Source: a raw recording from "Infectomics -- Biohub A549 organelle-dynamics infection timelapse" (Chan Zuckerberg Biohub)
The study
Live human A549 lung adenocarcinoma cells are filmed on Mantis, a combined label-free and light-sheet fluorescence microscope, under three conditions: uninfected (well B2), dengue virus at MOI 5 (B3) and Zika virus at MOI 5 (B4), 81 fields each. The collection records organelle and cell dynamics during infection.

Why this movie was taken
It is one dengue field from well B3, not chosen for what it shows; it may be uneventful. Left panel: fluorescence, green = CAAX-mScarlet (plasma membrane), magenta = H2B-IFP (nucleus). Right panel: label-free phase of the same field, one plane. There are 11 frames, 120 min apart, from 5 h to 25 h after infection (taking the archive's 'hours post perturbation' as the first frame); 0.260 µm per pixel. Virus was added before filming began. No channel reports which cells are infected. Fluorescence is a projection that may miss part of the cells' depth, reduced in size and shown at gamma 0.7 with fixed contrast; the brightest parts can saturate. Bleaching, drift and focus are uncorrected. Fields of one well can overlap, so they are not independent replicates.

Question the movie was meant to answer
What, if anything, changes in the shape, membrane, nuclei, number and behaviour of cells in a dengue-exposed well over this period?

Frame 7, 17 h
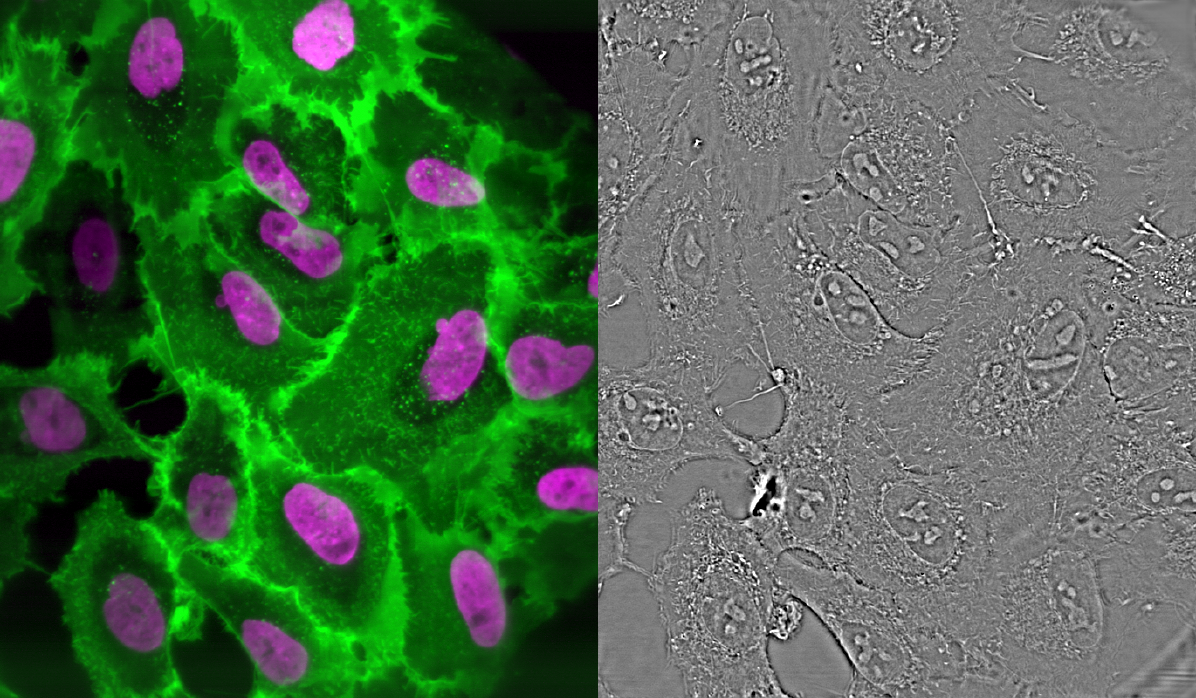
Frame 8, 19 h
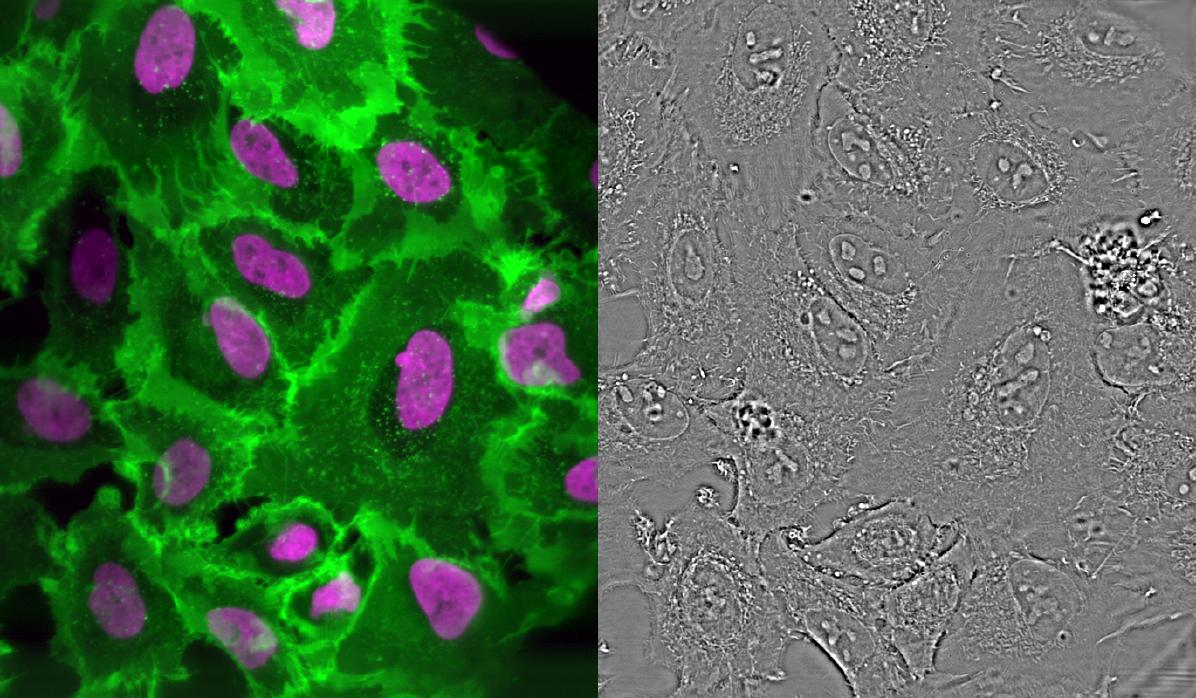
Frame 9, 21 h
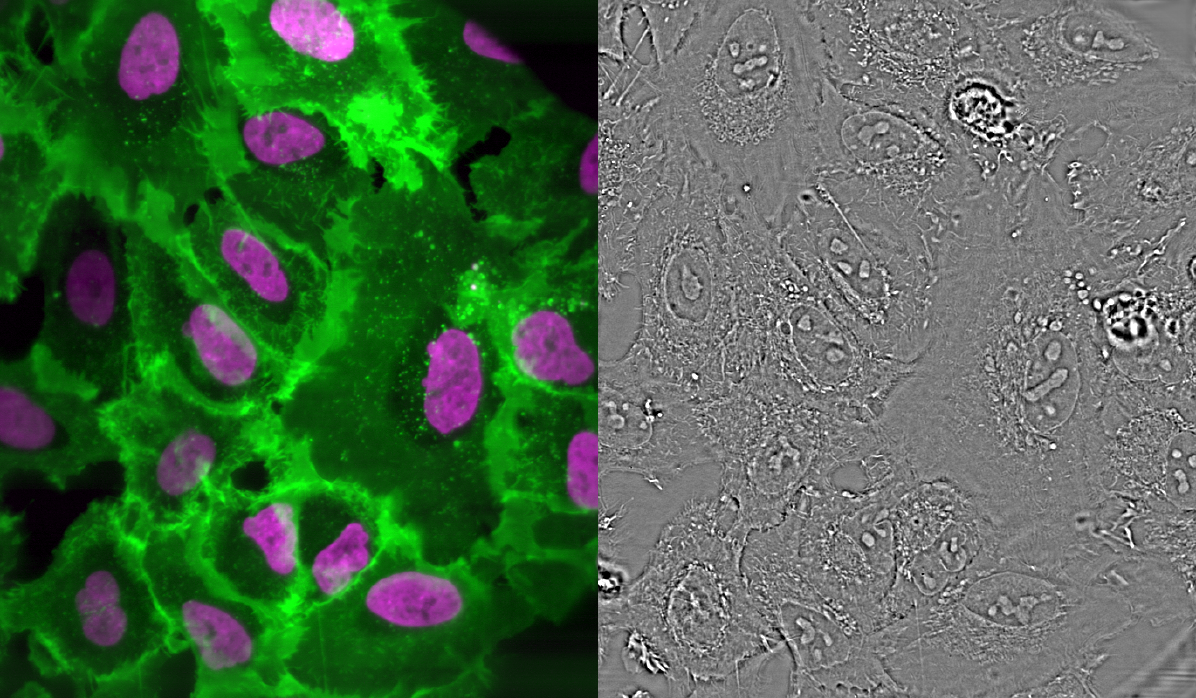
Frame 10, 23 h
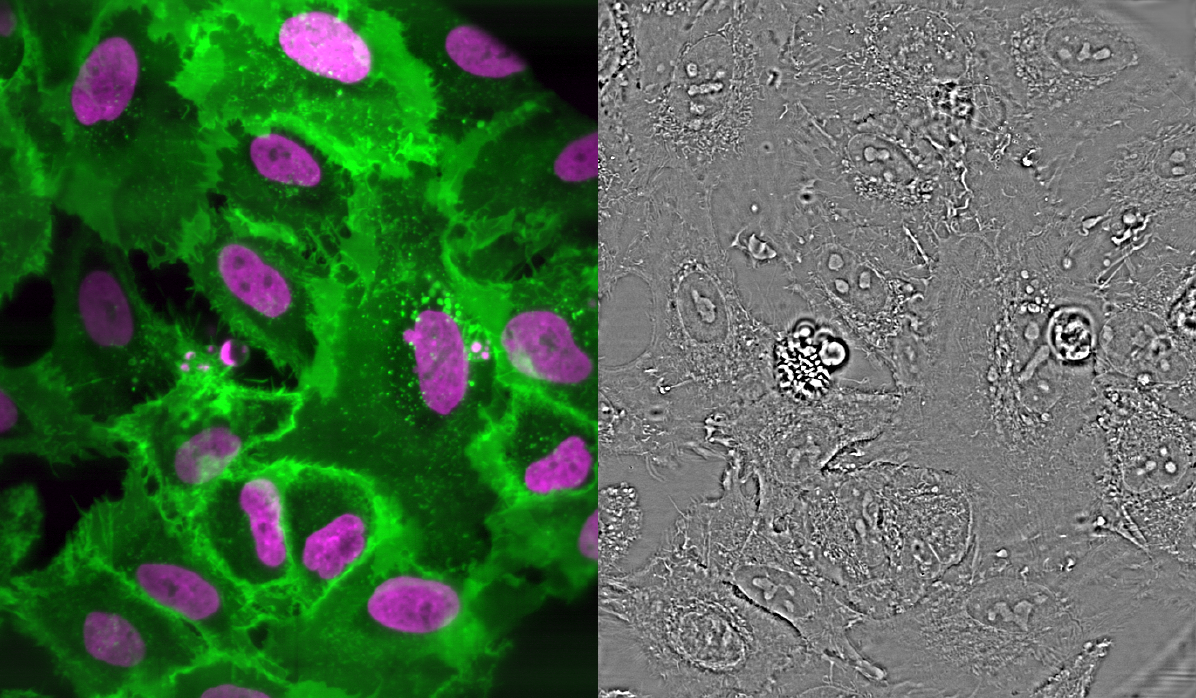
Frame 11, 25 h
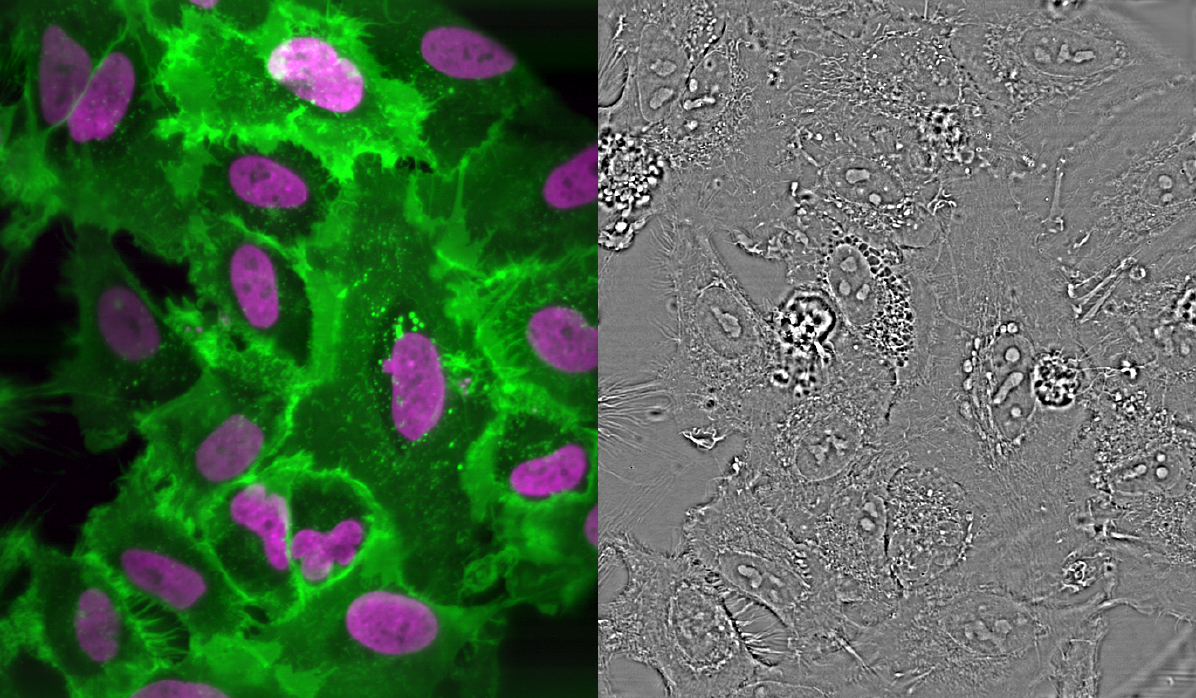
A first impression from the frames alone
Abrupt vacuolation of one living cell, with no obvious CAAX-rimmed vacuoles to match. Seen: between 23 and 25 h the cytoplasm fills with many phase-dark vacuoles while the H2B nucleus stays smooth and nucleoli persist. The CAAX image of the same cell shows no clear matching set of rimmed rings, although swollen CAAX vesicles are visible in the large cell nearby. Inference: if the vacuoles came from the plasma membrane (macropinocytosis or phagocytosis), CAAX rims would be expected, so their apparent absence leans toward ER or another internal origin. That would fit flavivirus-linked ER dilation, but infection is unmarked, the fluorescence projection may miss part of the cell's depth, and CAAX can be lost from maturing vacuoles.

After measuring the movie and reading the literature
Two cells in a dengue-exposed well suddenly vacuolate
Between two pictures taken two hours apart, two living cells in one dengue-exposed well each filled with watery-looking bubbles that show no detectable surface-membrane label, but neither the cause nor the origin of the bubbles could be tested.

What could not be tested comes first. Nothing marks infection, ER, endosomes or lysosomes, and both events fall in the last frame. The one comparison that could be run, dengue against uninfected fields, is not significant: 2 of about 58 nuclei against 0 of about 41 (Fisher p = 0.51).

What is seen is solid. A cell with ordinary cytoplasm through 23 h is packed with phase-dark, bright-walled vacuoles at 25 h, while its nucleus and nucleoli look unchanged. Segmented dark bodies in a box around it rise from 4-12 to 32, typically 1.3 µm wide. Nuclear area and H2B brightness are stable. Its neighbours keep normal texture, so focus or splicing is not the cause. The corpse beside it died one frame earlier than the reader implied. A second cell in another field of the same well does the same in the same interval, with larger, polygonal vacuoles. I found none in a third dengue field, two uninfected fields or one Zika field, read unblinded.

The reader was right that CAAX does not outline the vacuoles. Across 31 and 30 segmented vacuoles the mean rim excess is -0.7 ± 0.7 and 0.1 ± 0.3 grey levels, and a simulated rim of five would have been found. One group of vacuoles in an uninfected cell is CAAX-filled, so filling can be detected. But an isolated, 3 µm phase-dark vacuole in that same uninfected field has no CAAX either. Missing CAAX is therefore not special to dengue and does not identify ER. My first shift-based test also gave a false rim before vacuolation. The phase is one plane and the fluorescence a projection that may miss or blur the vacuoles: this could not create the vacuoles, but it could hide their rims.

I favour swelling of an internal compartment, most likely ER, at about 45%, and give about 30% that infection of that cell also caused it. CAAX-poor endosomal or macropinocytic vacuoles take about 25% and virus-independent stress about 20%.

No paper accompanies the record. The nearest result I opened is a review describing ER-derived vacuoles and paraptosis-like death in Zika-infected cells; the original was unavailable. Zika-infected myoblasts and dengue-exposed monocytes also vacuolate. What is left as new is small: a label-free sighting, in two dengue-exposed A549 cells, of a known kind of change, worth a blind count with ER and viral markers.

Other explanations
Macropinocytic or late endosomal vacuoles lacking visible CAAX: about 25%; for: fast onset, A549 cells can form macropinosome-derived vacuoles, CAAX can be lost or be too thin to see in a projection; against: no rim or filling in 61 segmented vacuoles on average, while some control vacuoles are filled. | Stress, osmotic, light or lysosomal vacuolation unrelated to virus, whatever the compartment: about 20%; for: Fisher p = 0.51, infection unmarked, uninfected cells have a few phase-dark vacuoles; against: no packed vacuolated cell in two uninfected fields, which excludes only rates above about 7%. | Swallowed corpse material: about 5%; for: a corpse lies near both cells; against: many uniform empty-looking vacuoles around the nucleus, no H2B debris seen in them. | Mitochondrial swelling: about 4%; cannot be separated from ER here. | Optical or splice artefact: about 1%; neighbours unchanged, two fields.

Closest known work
Nearest opened: PMC6971992 (passages), a review that reports, from Monel et al. 2017, time-lapse and EM of extensive ER-derived vacuoles and paraptosis-like death in Zika-infected cells. Same: flavivirus exposure, live filming, large cytoplasmic vacuoles. Differs: Zika, infection and ER origin established there; here neither is. Left as new: only a label-free sighting in 2 dengue-exposed A549 cells. | Monel et al. PMC5470047: tried, not in the open collection, so what it says on dengue is unchecked. | PMC7508361 (opened passages): Zika-infected human myoblasts, paraptosis-like vacuolation by EM; other virus and cell. | PMC8121593 (opened passages): dengue exposure vacuolates blood monocytes at 24 h (82.5% v. 24.1% mock), linked to TNF-alpha; dengue, but phagocytes and fixed smears. | PMC11721386 (opened passages): flavivirus-ER review, virions in dilated ER cisternae; no gross vacuolation in passages found. | PMC9267113 (opened passages): drug-induced macropinocytic vacuoles in A549, the main rival origin. | PMC6249643 (abstract only): label-free holotomography of cytopathic effects of vaccinia, herpes and rhinovirus.

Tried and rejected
Automated vacuole screens over 66 frames do not separate vacuolated cells from corpses and debris: uninfected and Zika regions score alike, so frequencies rest on unblinded visual reading. First CAAX test by image shifts gave a false positive before vacuolation and non-specific percentiles; replaced by per-vacuole measures inside cell outlines. A check masks include a few marginal gaps, which raise scatter. Uninfected control vacuoles are few (1-5 per frame) and the filled group varies (at frame 11 fill only 5 ± 18); registration there is weak (r~0.17, offset 2-4 px), modest in the second dengue cell (r~0.3, 2 px). Dark spaces around cells in the Zika field look like clefts or clear cytoplasm; undecided. A dark-specked patch cut by the edge of field 004008 and a dying round cell with dark holes in field 004005 are undecided and not counted.

